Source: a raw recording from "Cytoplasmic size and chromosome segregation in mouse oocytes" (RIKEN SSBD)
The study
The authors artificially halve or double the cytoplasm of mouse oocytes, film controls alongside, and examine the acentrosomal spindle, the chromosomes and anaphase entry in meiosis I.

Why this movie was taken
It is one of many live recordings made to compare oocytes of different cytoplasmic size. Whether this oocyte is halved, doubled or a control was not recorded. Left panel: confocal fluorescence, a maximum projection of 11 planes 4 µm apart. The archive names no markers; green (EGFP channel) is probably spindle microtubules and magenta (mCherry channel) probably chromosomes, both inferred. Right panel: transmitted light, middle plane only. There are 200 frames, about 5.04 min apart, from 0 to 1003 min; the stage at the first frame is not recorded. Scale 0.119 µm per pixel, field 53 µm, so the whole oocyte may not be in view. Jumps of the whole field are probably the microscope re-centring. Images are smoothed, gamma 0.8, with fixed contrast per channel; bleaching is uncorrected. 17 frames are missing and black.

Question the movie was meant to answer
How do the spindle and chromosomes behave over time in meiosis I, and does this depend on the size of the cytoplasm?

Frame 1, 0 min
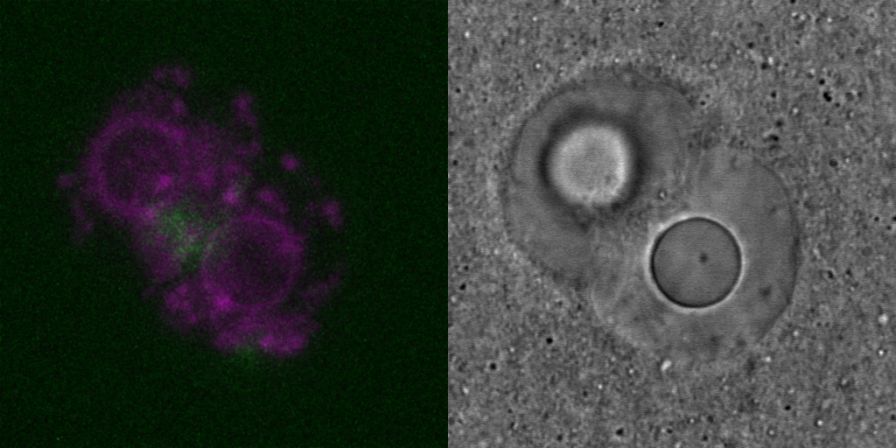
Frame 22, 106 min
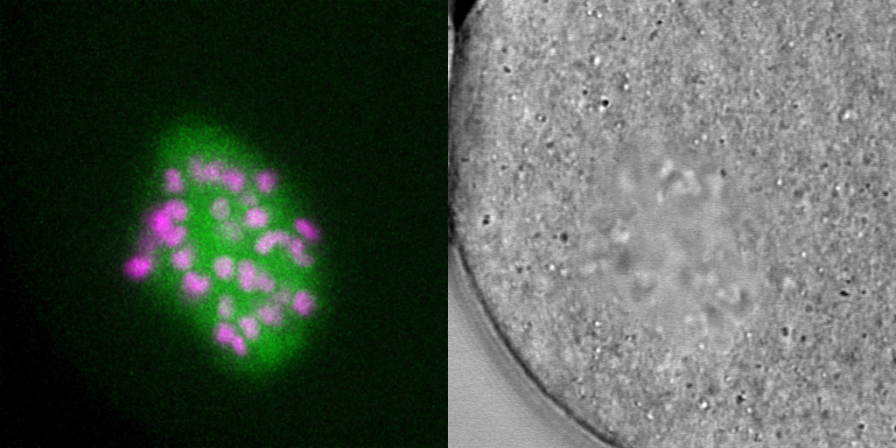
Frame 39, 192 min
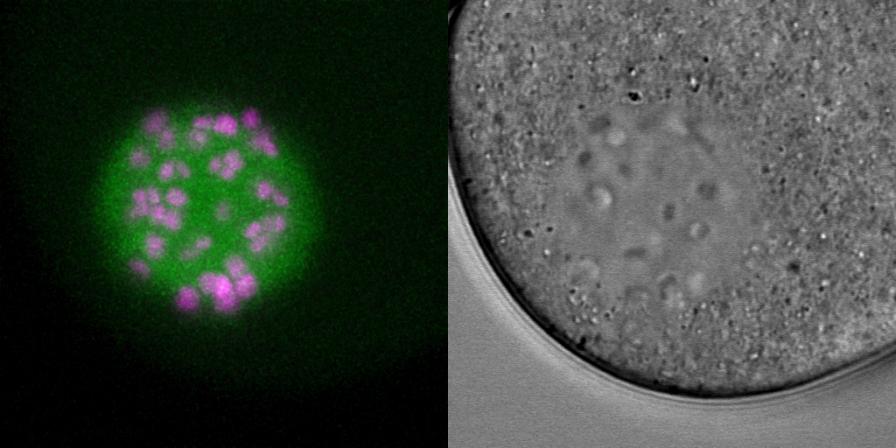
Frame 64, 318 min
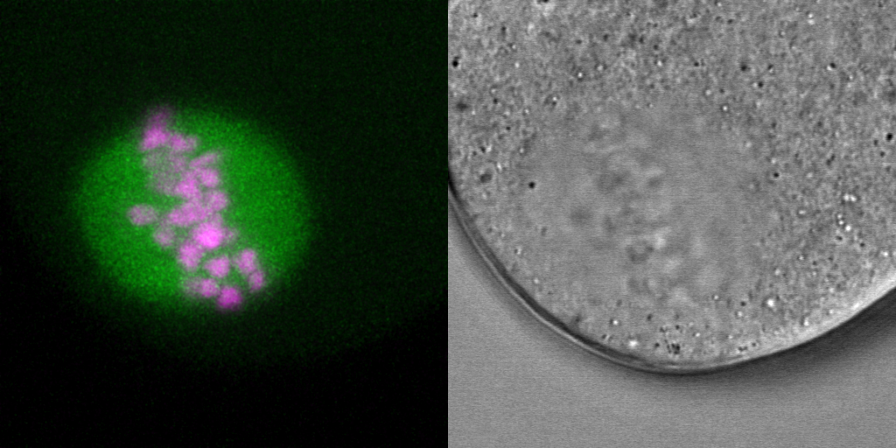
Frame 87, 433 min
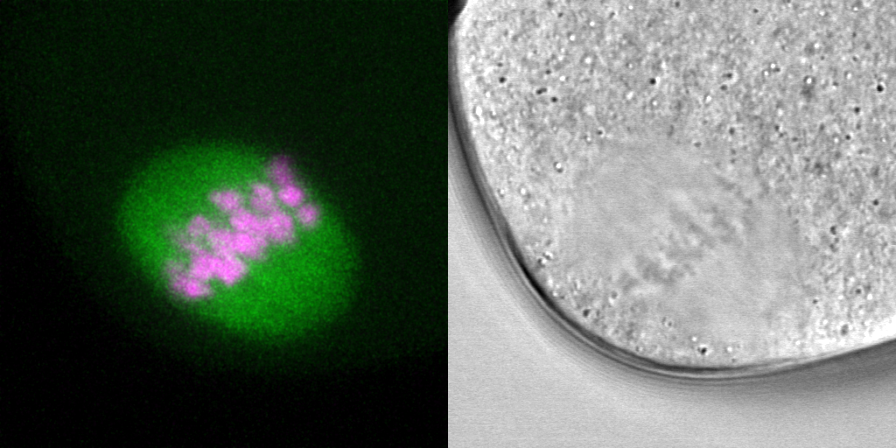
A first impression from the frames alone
Two nuclei in one cell pool their chromosomes into one spindle, so chromatin load and cytoplasmic size may be confounded. Seen: two intact germinal vesicles, each with one nucleolus, break down within about 10 min of each other. Their chromosomes enter one microtubule mass, with more than 30 bodies counted later. Established: one mouse oocyte has 20 bivalents. Inference: the cell carries two chromosome sets. If it is a fusion of two complete oocytes, cytoplasm and nuclear material doubled together. It would then keep the normal nucleus-to-cytoplasm ratio at a larger absolute size, which could separate the effect of volume from that of dilution. A naturally binucleate oocyte or a nuclear transfer is also possible. The background does not mention two nuclei.

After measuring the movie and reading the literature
Two egg nuclei build one shared division spindle
In one filmed mouse egg cell, two full nuclei break down together and pool about twice the usual chromosomes into one wide spindle; the cell was probably made by fusing two oocytes, but a doubled cell volume could not be shown.

Two things this report cannot show: how the cell was made, and that its cytoplasm is doubled. No preparation record exists, and rim fits give a median radius of 31.9 um, not above the 33.1 um of single-nucleus movie L7, although above L32 (25.5) and L19 (28.2). These are partial arcs of non-round cells. In frames 1-8 cytoplasm reaches all four field corners, so the fits understate size, but no volume follows.

What is seen concerns 1 of 4 oocytes. Frames 1-7 show two germinal vesicles (GVs) in common cytoplasm, each with its own nucleolus, in the single transmitted plane as well as in the projection. Both are intact at frame 7 and both have collapsed at frame 8, so they respond together within one 5-min interval. Their chromatin footprint, 769-840 um2, is about twice that of the single GVs, 345-433 um2.

The same detector then finds a median of 35 chromosome bodies, against 19, 17 and 19 in the three others. Overlaid pairs of single-nucleus frames give 32.5-38, so the count fits two sets but is not an exact 40. Chromatin area is only 1.6-1.8 times that of the others, short of two, plausibly through overlap. Projection would lower the count, not double it. One spindle forms, 482 against 223-327 um2; it is wider (22.8 against about 15 um) but not longer than L19's. One anaphase and one polar body follow.

Fusion of two nucleated oocytes is the leading inference (about 65%): the zona is missing here and present in L7, the study manipulates cytoplasm, and the same laboratory later electrofused zona-free GV oocytes with MII oocytes. A transferred GV (about 20%) fits the unremarkable fitted radius; a natural binucleate (about 12%) is rare but known in humans. Zona loss in L32 and L19, which have one GV, limits that argument.

The claim of confounding is narrowed to a caution: this cell must not be read as cytoplasm alone doubled. It says nothing about the study, whose text, captions and Methods were not available; only the abstract was. The nearest opened work, PMC7253481, fused a GV with an MII oocyte; PMC12800424 varied size and DNA ratio in embryos. What remains is one live example, probably engineered, of two GVs sharing one MI spindle.

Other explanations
1) Extra GV transferred into an oocyte of normal volume, about 20%. For: all nuclear features, and fitted radius no larger than L7. Against: cell fills the field in frames 1-8; not suggested by the abstract. Test: whole-cell volume, not possible in this field. 
2) Natural binucleate oocyte, about 12%. For: in humans 30 of 10412 oocytes were giant, and 3 of 16 mature giants had one spindle complex. Against: rare; 13 of 16 had two; zona-free cell in a manipulation study. Human, later stage, so a weak comparison. 
3) One lobed nucleus or two separate apposed cells, under 2%. Against: two outlines, two nucleoli, cytoplasm around both, one spindle. A thin membrane between them cannot be excluded by light alone, but pooling of chromosomes excludes lasting separation. 
4) Projection, detector or excerpt artefact, under 2%. The two nuclei are also seen in the single transmitted plane, so maximum projection did not create them. Projection hides bodies and so lowers the count; it does not double it. The same detector gives 17-19 in three cells. Missing frames 13, 14 and 16 do not cover breakdown (frames 7-8).

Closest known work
Nearest opened: PMC7253481 (opened by keyword). Same laboratory, electrofusion of zona-free GV and MII mouse oocytes, one MI spindle imaged. Differs: unequal stages, not two GVs pooling. 
PMC12800424 (by keyword): fused mouse MII oocytes, doubled diploid against doubled tetraploid embryos; ratio rather than size matters. Same logic; differs: embryos, mitosis. 
PMC8254173 (by keyword): human giant oocytes, 13 of 16 with two spindle complexes, 3 with one. Differs: natural, human, endpoint. 
PMC3220673 (opened in part): halved mouse oocytes with 0, 1, 19 or 20 bivalents. Differs: less cytoplasm and fewer chromosomes. 
PMC4728387 (by keyword): mouse-pig GV exchange, spindle size attributed to cytoplasm components. Differs: no second GV. 
Left as new relative to these: only a live single example of two GVs forming one MI spindle. Closed papers were not searched.

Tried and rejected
Cell size by texture edge: nothing, then partial arcs that miss the outline, 34.8 um against about 30 in L32 and L19, L7 too few frames. Rim fit follows the rim but on partial arcs; reported as adverse, not as volume. Corner test: not decisive, L7 passes in 2 of 7 frames. Integrated magenta, median 60 against 36, 35 and 27 (ratio 1.7-2.2): points the expected way but not used, contrast is set per movie. Automatic anaphase timing fired on prometaphase clusters. First spindle-area run dropped the main MI spindle by a size cut, repeated.

